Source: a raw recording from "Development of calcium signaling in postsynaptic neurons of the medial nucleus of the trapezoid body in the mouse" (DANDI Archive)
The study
The medial nucleus of the trapezoid body (MNTB) is an auditory brainstem relay of glycinergic neurons, each driven by a giant glutamatergic synapse, the calyx of Held. The authors image calcium in MNTB neurons in brainstem slices from mice aged one day to three weeks, spanning hearing onset (about day 12), while giving transmitter receptor agonists or trains of electrical stimuli.

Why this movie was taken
It is one of many recordings across ages and agonists, made to compare receptor-driven calcium signals; it was not chosen for what it shows and may be uneventful. Here AMPA, an agonist of AMPA-type glutamate receptors, is applied to a slice from a female mouse at postnatal day 7, before hearing onset. Application time and dose are not stored. Widefield GCaMP fluorescence brightens as calcium rises. Left: fluorescence, not bleaching-corrected. Right: dF/F against the first 40 s, roughly bleaching-corrected using the last 40 s, lightly smoothed; dark grey is no change, black -4.6%, white +13.8%. Motion is not corrected: paired light and dark edges suggest tissue movement, slowly darkening cells may be bleaching, and bands or uniform shifts may be optical. Every second raw frame is shown (100 frames, about 6 s apart, 0 to 594.9 s), pixels binned 4x4. Scale is not recorded; orientation may be rotated or mirrored.

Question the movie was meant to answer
Does calcium in P7 MNTB neurons change during the AMPA recording and, if so, when, in which cells and for how long?

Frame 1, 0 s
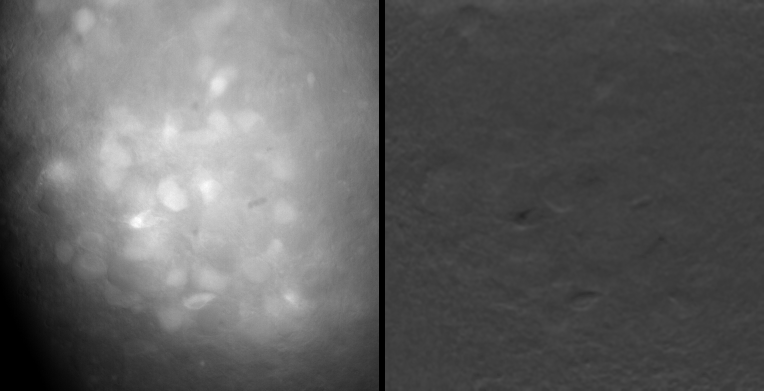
The medial nucleus of the trapezoid body is resting in this slice, its principal neurons packed together as rounded GCaMP-filled somata amid a diffuse glow, probably from neuropil and out-of-focus cells. In the intact brainstem, each neuron is driven mainly by one calyx of Held and sends glycinergic inhibition to other auditory nuclei. At P7, before hearing onset, calyces are still maturing, and activity in vivo comes from spontaneous cochlear bursts; the slice has lost that input.

AMPA in the bath should bypass the calyx and open the neurons' own receptors. Cation entry would depolarize them, and calcium could rise through voltage-gated channels and through any AMPA receptors lacking edited GluA2, which are known to be calcium-permeable. Pumps, exchangers and stores would then set how long the rise lasts.

For now no soma stands out as active: dF/F is almost uniform, though this frame belongs to its own baseline, so near-zero values are partly built in. The few light-dark edge pairs along bright cells fit slight tissue movement better than calcium. A few somata are much brighter than their neighbours, which could reflect more GCaMP, shallower position, or high resting calcium in stressed cells; one frame cannot separate these.

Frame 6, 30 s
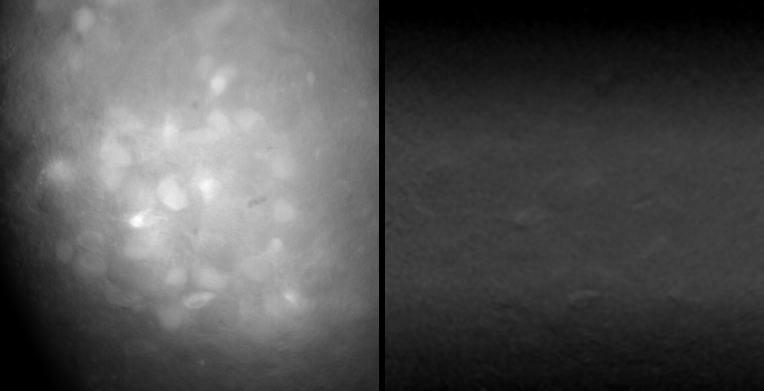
The MNTB neurons stay at rest through these 30 s, with no sign yet of AMPA receptors driving calcium entry across the nucleus, or of large spontaneous calcium rises. That fits a slice cut off from the cochlea, although single action potentials may raise calcium too little to show, and brief transients could fall between frames 6 s apart.

The dF/F drop near the top and bottom of the field at 30 s is probably not falling calcium. It appears within one frame as straight bands that cross somata and neuropil alike, so uneven illumination or readout explains it better than cells extruding calcium together.

The brightest soma goes from slightly dark to slightly light. Edges on other cells fade and reverse in step, which shows slow tissue drift, but this cell lightens over its whole body by nearly 2% beyond what the shift accounts for, so a slow focus change or a small calcium rise in it is also possible. These frames are still baseline, so a small, slow calcium change would be partly hidden.

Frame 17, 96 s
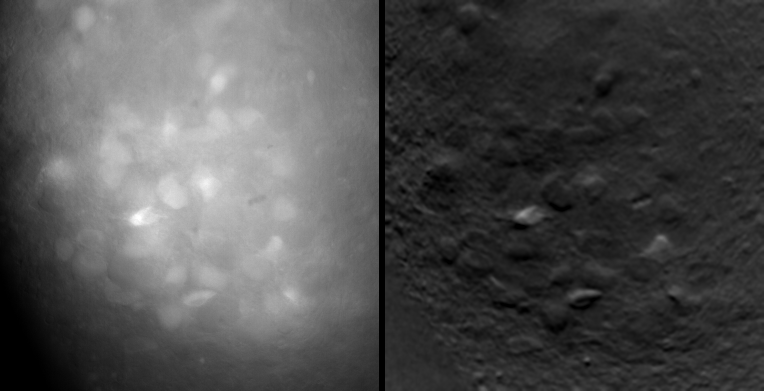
The MNTB neurons still show no shared calcium rise by 96 s, but one cell produces a brief transient. A diffuse soma beside the brightest one, toward the left flank of the cluster, lightens within one frame at 54 s by just over 1% against its surroundings, and is back at its earlier level by about 80 s. A fast onset and slower decay are what GCaMP would report after a burst of spikes, and the cells around it do not step with it, so this is probably spontaneous activity.

The slice meanwhile creeps in one direction, giving somata and neuropil light upper and dark lower edges, perhaps as it settles or swells in the perfusion.

The brightest soma, a smaller angular one nearer the far edge of the cluster and a bright central one also lighten gradually across their bodies, by roughly 1-4% beyond the creep. They rise smoothly over about a minute while another bright soma fades slightly, so a change of focus is likelier than an AMPA response, though a slow calcium rise is possible.

The banded dimming returned at 48-54 s and vanished by 60 s, supporting an optical origin.

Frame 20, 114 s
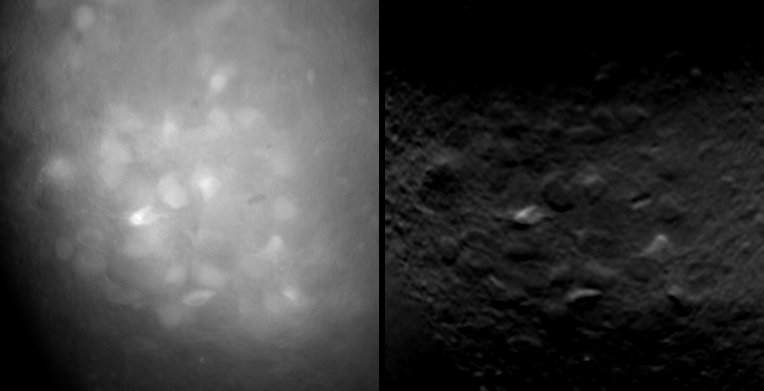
The MNTB neurons remain unresponsive through 114 s. No soma brightens beyond its level at 96 s, and the cell that flashed at 54 s is back at rest, so there is still no sign of AMPA receptors driving enough calcium entry to see. Either the drug has not reached these cells, or depolarization and receptor calcium permeability are too small to lift somatic calcium.

The brightest soma and the smaller angular one have levelled off, although the slice goes on creeping at close to its earlier pace. In-plane movement alone therefore does not explain why they lightened; a focus change that has run its course, or a small steady calcium elevation, would fit better. A dark sliver within the cluster still marks the creep: its light and dark edges are reversed relative to those of bright somata, as expected if both were displaced the same way.

The deep darkening of the outer field at 114 s is the banded optical dimming again, not calcium clearance.

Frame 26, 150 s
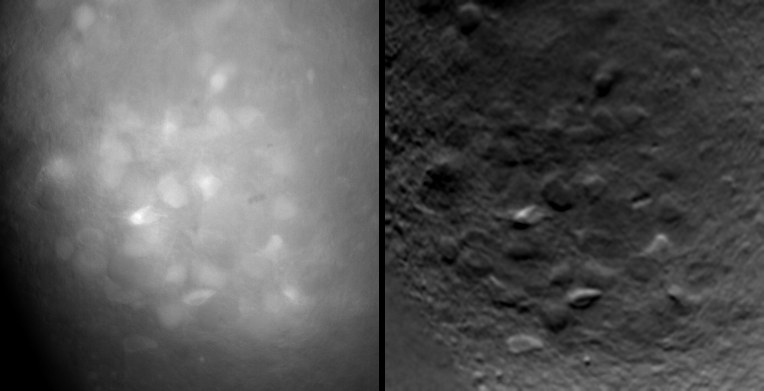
Calcium begins to rise at 150 s, and the clearest case lies outside the main MNTB cluster. A flattened soma beyond its lower edge stays level with its surroundings through 144 s, when only a drifting outline betrays it, then gains almost 2% over them within one frame, also in raw fluorescence. It lightens across its whole body, so rising calcium fits better than movement, though its identity is unknown. The diffuse soma that flashed at 54 s gains a little in the same frame, which makes a local focus shift a weaker explanation.

At 150 s, the surrounding tissue also lightens diffusely along the lower and right margins. AMPA may be arriving from that side and depolarizing neuropil and out-of-focus cells, with calcium entering through voltage-gated channels or calcium-permeable receptors. One frame cannot exclude an optical change, so the glow must persist or advance to count.

Most principal neurons in the cluster do not yet rise above the tissue around them. The brightest soma and the angular one hold their level while the slice keeps creeping, so neither is responding.

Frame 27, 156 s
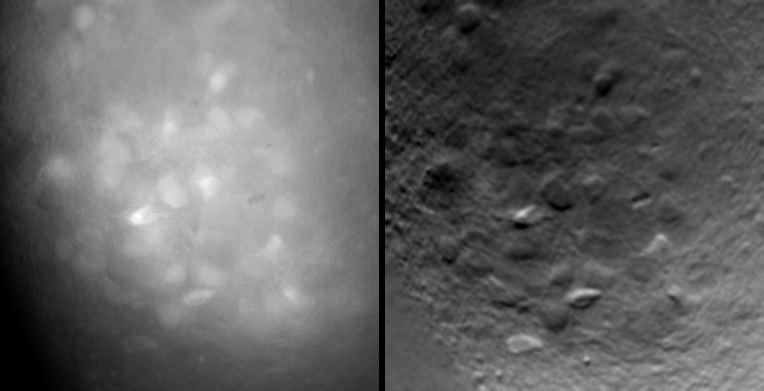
The diffuse lightening at the lower and right margins has persisted and strengthened, and it now reaches into the adjacent part of the MNTB cluster while the opposite side stays dark. That meets the test set at 150 s and favours a calcium response. AMPA is probably spreading in from that side, depolarizing neuropil and out-of-focus cells so that calcium enters through voltage-gated channels or calcium-permeable receptors. Raw fluorescence, which had been falling as GCaMP bleached, has turned upward.

Individual cells support this. The flattened soma below the cluster climbs further, to about 2.4% above its surroundings, and the diffuse soma near the left flank rises by a similar amount although the general glow is still weak there. Two patches at the lower edge of the cluster begin to lift as well. Separate cells starting together are hard to explain by drifting illumination, and the slice has barely moved.

Most principal somata, however, lighten only as much as the tissue between them, and a ring-like one stays slightly darker. Light from neuropil and deeper cells may be covering their own signals.

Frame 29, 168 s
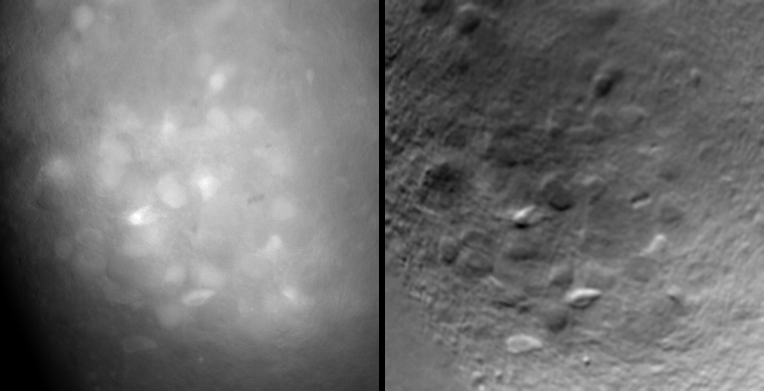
The tissue response keeps growing through 168 s and spreads into more of the MNTB cluster, while the opposite side lags. Mean fluorescence across the cluster is now about 5% above its level at 144 s. A gradual build-up that advances from one margin fits AMPA washing in and depolarizing neurons and neuropil; an illumination change should reach the whole field at once.

A second flattened soma, inside the lower edge of the cluster, now joins. It had carried only drift edges, but its whole body is gaining on its surroundings. The diffuse soma near the left flank has passed its peak, and the flattened soma below the cluster holds at its new level, so these early responders already differ in time course. Other principal somata rise about as much as the tissue around them, and several stay slightly darker than it, so their own calcium cannot be separated from the glow.

The slice also begins to shift sideways as the fluorescence rises, by roughly a twentieth of a soma's width. Swelling of depolarized tissue or a change in solution flow could do this; it sharpens edges but cannot brighten the whole field.

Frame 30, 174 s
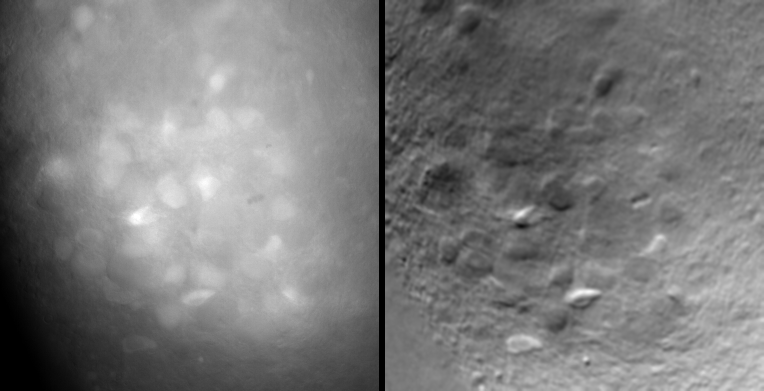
The broad response still builds, now over the upper and right parts of the MNTB field and more of the cluster, and it is probably calcium. Between 168 and 174 s, somata, the tissue between them and the surroundings of the dark sliver all lift by a similar small amount. Such evenness alone could be optical, but widefield light from neuropil and out-of-focus cells would look the same, and the lift has now grown over five frames, from one side, together with individual cells.

Timing supports this too. In most companion recordings examined, with AMPA at P7 or P21 and with NMDA in this same mouse, fluorescence also turns upward between about 145 and 170 s, so the onset probably marks arrival of the agonist. One P7 AMPA recording hardly rose, and no vehicle recording is available, so an effect of changing solutions is not excluded.

The flattened soma inside the cluster keeps gaining and the one below it holds. The angular cell and the brightest soma do not rise above their surroundings. The sideways shift of the slice continues, so some edges are still movement.

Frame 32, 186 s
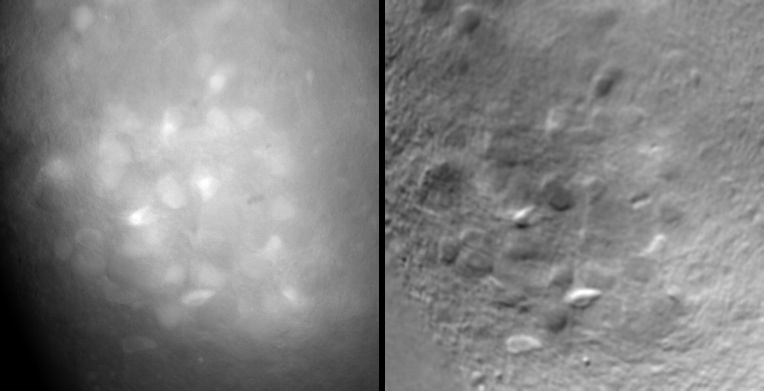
The first strong rise of a single soma inside the MNTB cluster appears by 186 s, on top of the broad response. A soma near the upper edge lightens slightly at 180 s and is more than 2% above its surroundings at 186 s, with the same in raw fluorescence. A soma on the left flank starts faintly at 186 s. A diffuse patch on the right side of the cluster has been building since about 162 s, probably neuropil or an out-of-focus cell, and the flattened soma inside the lower edge keeps climbing. The sideways shift of the slice is nearly complete, so fresh drift is a poor explanation.

The surrounding tissue also lifts further, now toward the left, while several principal somata stay darker than the tissue between them. This patchiness favours calcium over a change in light: scattered neurons or processes are probably depolarizing, with calcium entering through voltage-gated channels or calcium-permeable AMPA receptors. The flattened soma below the cluster, the angular cell and the brightest soma show no clear new rise above their surroundings.

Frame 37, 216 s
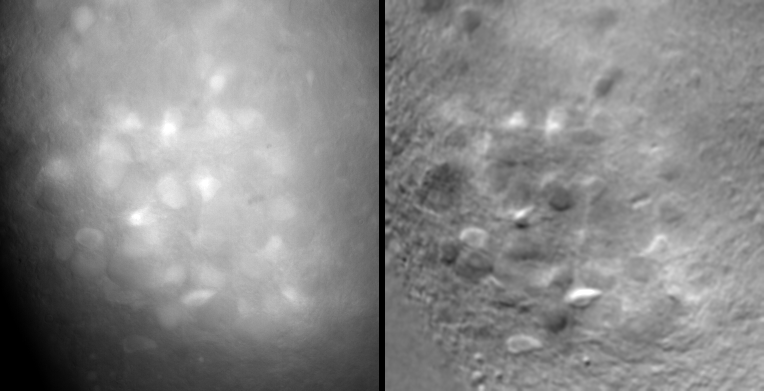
Individual MNTB cells now respond one after another, the clearest evidence so far of calcium entry during the AMPA recording. The upper-edge soma flagged at 186 s climbs until about 198 s, then holds at 5-6% above its surroundings. A soma on the left flank strengthens from 186 to 216 s, mostly around its rim, as expected if GCaMP is sparse in the nucleus. A third, just left of the first, starts at 198 s and reaches nearly 7% by 210 s. A patch at the upper left of the cluster follows from about 204 s. Raw fluorescence rises too, and the rises survive allowance for tissue movement.

The staggered, sustained rises fit AMPA reaching cells at different times, or cells differing in receptor number and excitability; continued depolarization probably keeps calcium entry ahead of extrusion. The later cells lie farther left, as a drug front would predict, but a few cells cannot establish one.

The broad response crests here: mean fluorescence across the cluster levels off near 192-198 s, about 9% above its level at 144 s, and the right side, among the first to rise, is already falling. Most principal somata share this rise without exceeding the tissue around them.

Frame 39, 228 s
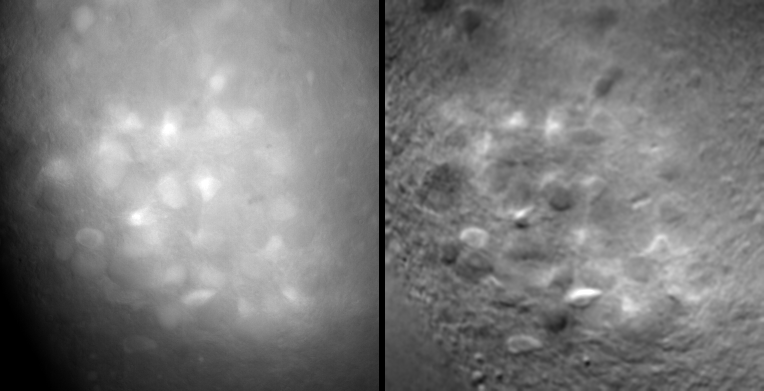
More MNTB cells join the response while the earlier ones stay elevated, so calcium is still being recruited cell by cell. A soma near the lower right edge of the cluster, beyond the flattened cell that lies inside it, begins to lighten at 210-216 s and is clearly bright by 228 s, also in raw fluorescence. A small spot in the middle of the cluster, at the end of a thin line that may be a neurite, strengthens over the same frames, as does a patch at the upper left. They also rise when movement is allowed for, so calcium entry fits better than drift.

The lower right soma lies well away from the recent responders, in the region where the broad response began early, yet it responds late. That weakens the leftward drug front suggested at 216 s; differences in depth, AMPA receptor number or excitability probably matter more. The earlier somata decay little, consistent with continued depolarization.

The outer field dims within one frame at 228 s while local responses persist, so this is probably optical rather than calcium clearance. Most principal somata still do not rise above the tissue around them.

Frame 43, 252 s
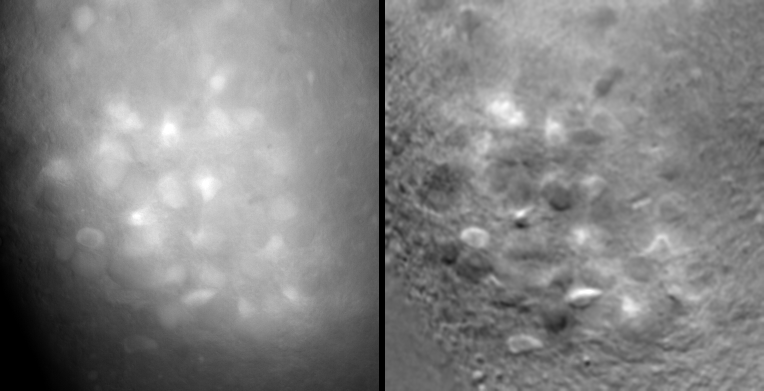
Calcium recruitment continues, with the strongest new rise in a cell touching an earlier responder. Just up and to the left of the soma that joined at 198-210 s, a neighbouring cell, faint at 234 s, lightens at 240 s and climbs steadily to 252 s, with a matching gain in raw fluorescence. The gain is the same when tissue movement is allowed for, so this is calcium entry rather than drift. A ramp over nearly 20 s suggests entry outrunning extrusion during lasting depolarization, not one brief burst of spikes. That two adjacent cells responded some 35 s apart argues that local drug arrival alone does not set the timing; depth, receptor number or excitability probably contribute.

The upper-edge, left-flank and lower right somata hold most of their elevation, and the mid-cluster spot strengthens to about 5% above its surroundings. Most principal somata still follow the general glow. That glow is fading on the right side, where it began early, although the decline is close to the earlier rate of bleaching and cannot be read as recovery by itself. The outer field recovered by 234 s, supporting an optical origin for the 228 s dimming.

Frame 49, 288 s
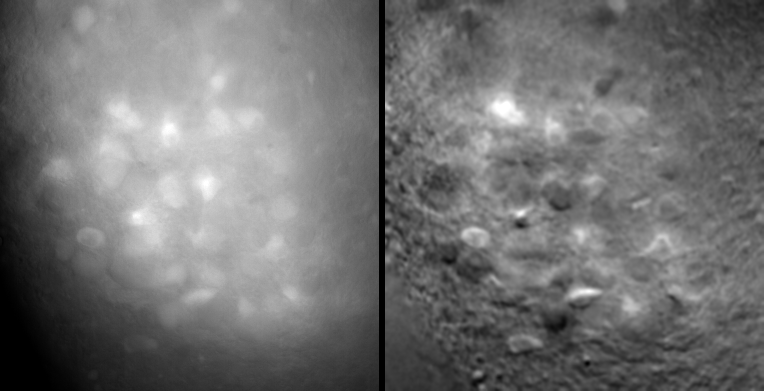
MNTB cells now diverge: calcium is still being recruited in some while it starts to fall in others. The late responder in the adjacent pair climbs until about 276 s, then holds near 9% above its surroundings, the largest rise so far. A soma at the upper right of the cluster, beside a ring-like cell, lightens faintly from 270-276 s and clearly by 288 s, with a raw gain and no matching change in its neighbour, so calcium entry fits best.

The lower right soma fades gradually after a peak near 240 s and the mid-cluster spot weakens too, but each has lost only a modest part of its rise by 288 s. Extrusion or uptake may now slightly exceed entry there, perhaps as calcium channels inactivate or AMPA receptors desensitize. In developing hippocampal slices the inward current from a 30 s AMPA pulse was gone within three minutes [PMC3317613], so a slow wane would not be surprising. Because other cells are still rising, drug washout alone explains this poorly. Bleaching should dim a cell and its surroundings alike, but a focus change may contribute.

The abrupt outer dimming at 258 and 288 s is probably optical.

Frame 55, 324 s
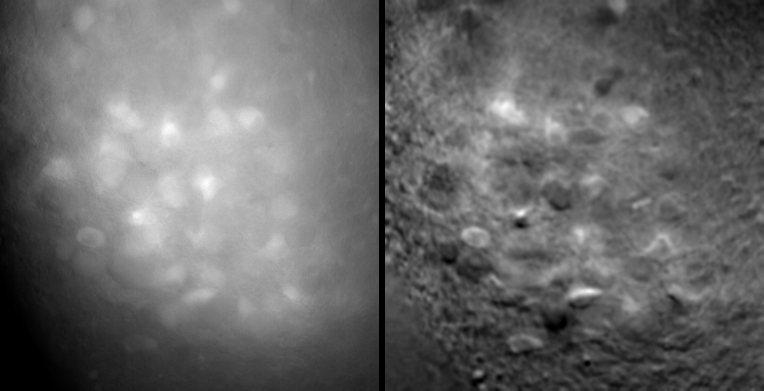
The handover between cells sharpens: calcium climbs in the upper right soma while the strongest responders lose it. The soma beside the ring-like cell strengthens steadily from 288 s to about 312 s, then roughly holds, and it is also brighter in raw fluorescence. The ring-like neighbour stays flat with its outline fixed, so this is calcium entry into one cell rather than drift or a local focus change.

The adjacent pair fades gradually from about 300 s, its earlier member having already begun, but both remain well above their surroundings. The late responder's plateau was therefore short, and slow decline over tens of seconds suggests extrusion and uptake gaining on waning entry, probably as AMPA receptors desensitize or calcium channels inactivate. One cell rising as others fall again argues against washout or bleaching as the sole cause.

The lower right soma keeps fading, and the upper-edge soma does so more slowly. The outer dimming at 324 s is abrupt and probably optical.

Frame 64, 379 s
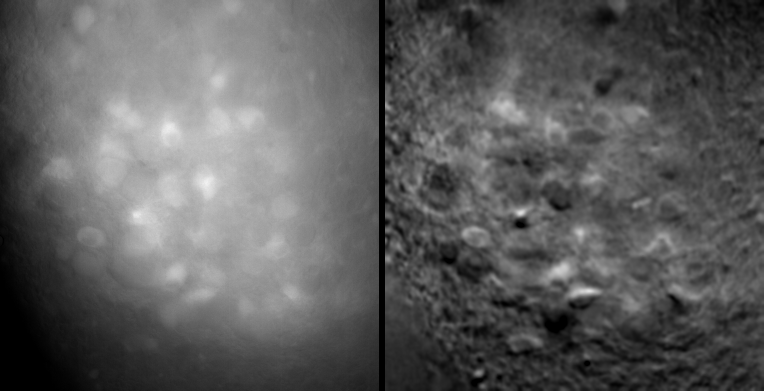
A new cell takes up calcium as earlier responders lose it, so recruitment continues more than two minutes after the first strong somatic rises. A soma at the lower edge of the cluster, just above and left of the flattened cell that lies inside it, begins to lighten at about 324-330 s, climbs through 349 s and peaks near 361 s at almost 7% above its surroundings. Its raw fluorescence rises too, and the gain survives allowance for tissue movement, so calcium entry fits better than drift. As in the earlier late responder, a ramp over some 30 s suggests lasting depolarization, with entry outrunning extrusion.

The adjacent pair keeps fading, and the upper right soma, after its short plateau, also declines by 379 s. The upper-edge soma, the first of the pair and the lower right soma have each fallen to about half their peak, some two and a half minutes after they rose. Each cell thus follows its own schedule. Waning entry with continued clearance probably ends these rises, though desensitization and channel inactivation cannot be separated here. The dimming of the outer field at 379 s is probably optical and exaggerates the final fading.

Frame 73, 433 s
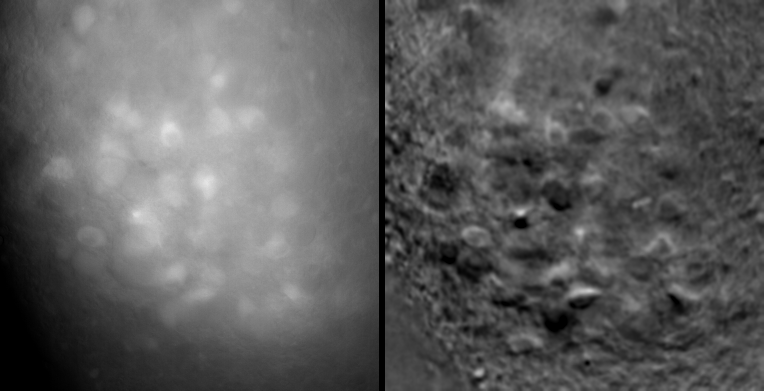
Most MNTB responders are losing calcium between 379 and 433 s, but recruitment has not quite stopped. In the middle of the cluster, just above the mid-cluster spot, a blurred round patch begins to brighten at about 409 s and climbs to 433 s, gaining more than 2% on its surroundings. Its size and soft edge suggest an out-of-focus soma, and its onset is confined to that place, so late calcium entry fits best.

The lower-edge soma fades from about 385 s but still keeps roughly 60% of its rise at 433 s. The first member of the adjacent pair has lost about two thirds of its rise and the late member just over half, while the left-flank soma and the mid-cluster spot decline more slowly. Each cell seems to clear calcium at its own pace; falling AMPA, desensitization and channel inactivation could all contribute. The general fading of the field is close to the bleaching rate before the response, so only these changes against neighbouring tissue speak for recovery.

The flattened soma below the cluster has faded most of the way to its surroundings. The one inside the cluster carries light and dark edges from the creeping slice, but beneath them it too has lost about half its rise.

The outer field recovered by 385 s, confirming that the 379 s dimming was not clearance.

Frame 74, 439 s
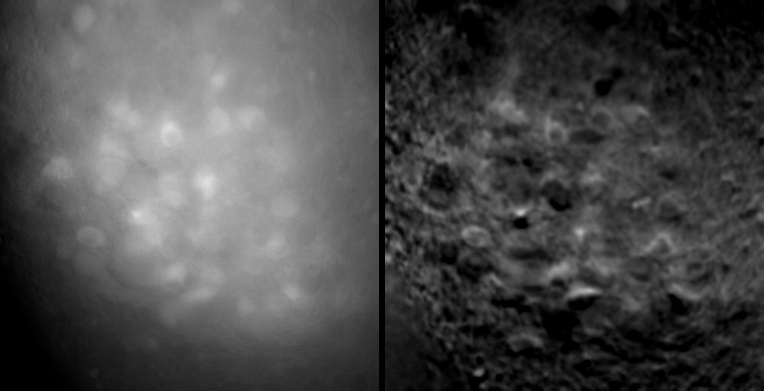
The MNTB neurons show no new onset between 433 and 439 s, though the blurred patch in the middle of the cluster seems to keep gaining. Decline elsewhere is too slow to measure over one 6 s step. The adjacent pair, the left-flank soma and the mid-cluster spot all look darker, but each keeps about the same contrast against the tissue around it, so their residual calcium elevation has probably not collapsed. Calcium entry in these cells may still nearly balance extrusion and uptake, although focus changes cannot be excluded.

The darkening spans somata, neuropil and already dark cells within one frame and is deepest toward the top and bottom of the field. Pumps and exchangers would be unlikely to clear calcium from all of these at once, so this is probably the recurring optical dimming, here reaching further into the cluster. Cell edges, including the light-dark pair on the flattened cell inside the cluster, stay put, so fresh tissue movement is not the cause either.

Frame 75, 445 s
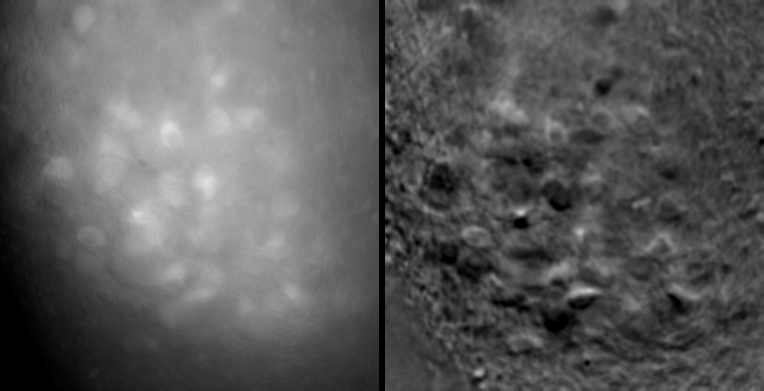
The MNTB neurons show no new onset between 439 and 445 s, while the blurred patch above the mid-cluster spot goes on brightening slowly. Somata, neuropil and persistently dark cells all regain brightness within one frame, most strongly toward the top and bottom of the field. This supports reading the 439 s darkening as optical: a real calcium loss would not be expected to reverse together in cells that had been responding so differently.

With that dimming gone, the adjacent pair, the rim of the left-flank soma and the mid-cluster spot are still lighter than the tissue around them, by about the same margin as before. Their calcium is therefore probably still above baseline, with clearance only slowly outpacing a weak remaining entry, although focus limits how far the absolute level can be trusted. The flattened cell inside the cluster keeps its light-dark edges, which mark displacement, so its small remaining elevation is hard to see directly.

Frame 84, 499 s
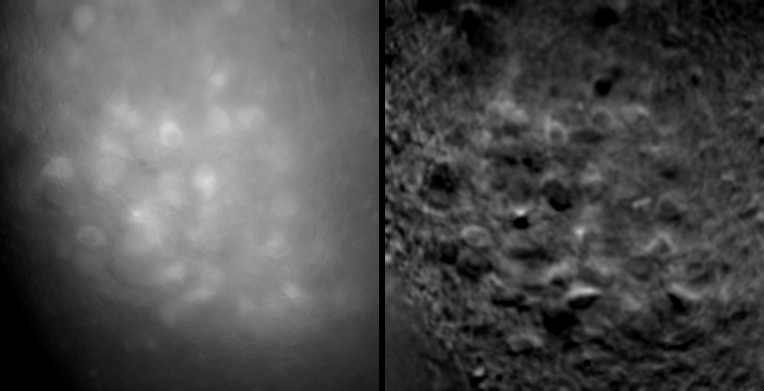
The MNTB neurons move toward quiet between 445 and 499 s. The blurred mid-cluster patch climbs until about 457-463 s, to some 4% above its level before it began, and then levels off, so calcium was still being taken up more than five minutes after the first responses. No further soma starts after it.

The older responders decline slowly against their surroundings. The lower-edge soma loses most, the adjacent pair loses a little, and the left-flank soma's rim and the mid-cluster spot stay nearly as distinct. A weak remaining entry almost balanced by pumps and exchangers could hold calcium up, and AMPA washing out or receptors and channels staying desensitized or inactivated would end new recruitment; the movie cannot say which. Focus adds uncertainty, because the slice keeps creeping and the image is slowly losing fine detail. The persistently dark cells are probably part of that, or of uneven bleaching.

The outer field darkens abruptly at 499 s across cells and neuropil alike, again probably optical rather than calcium clearance.

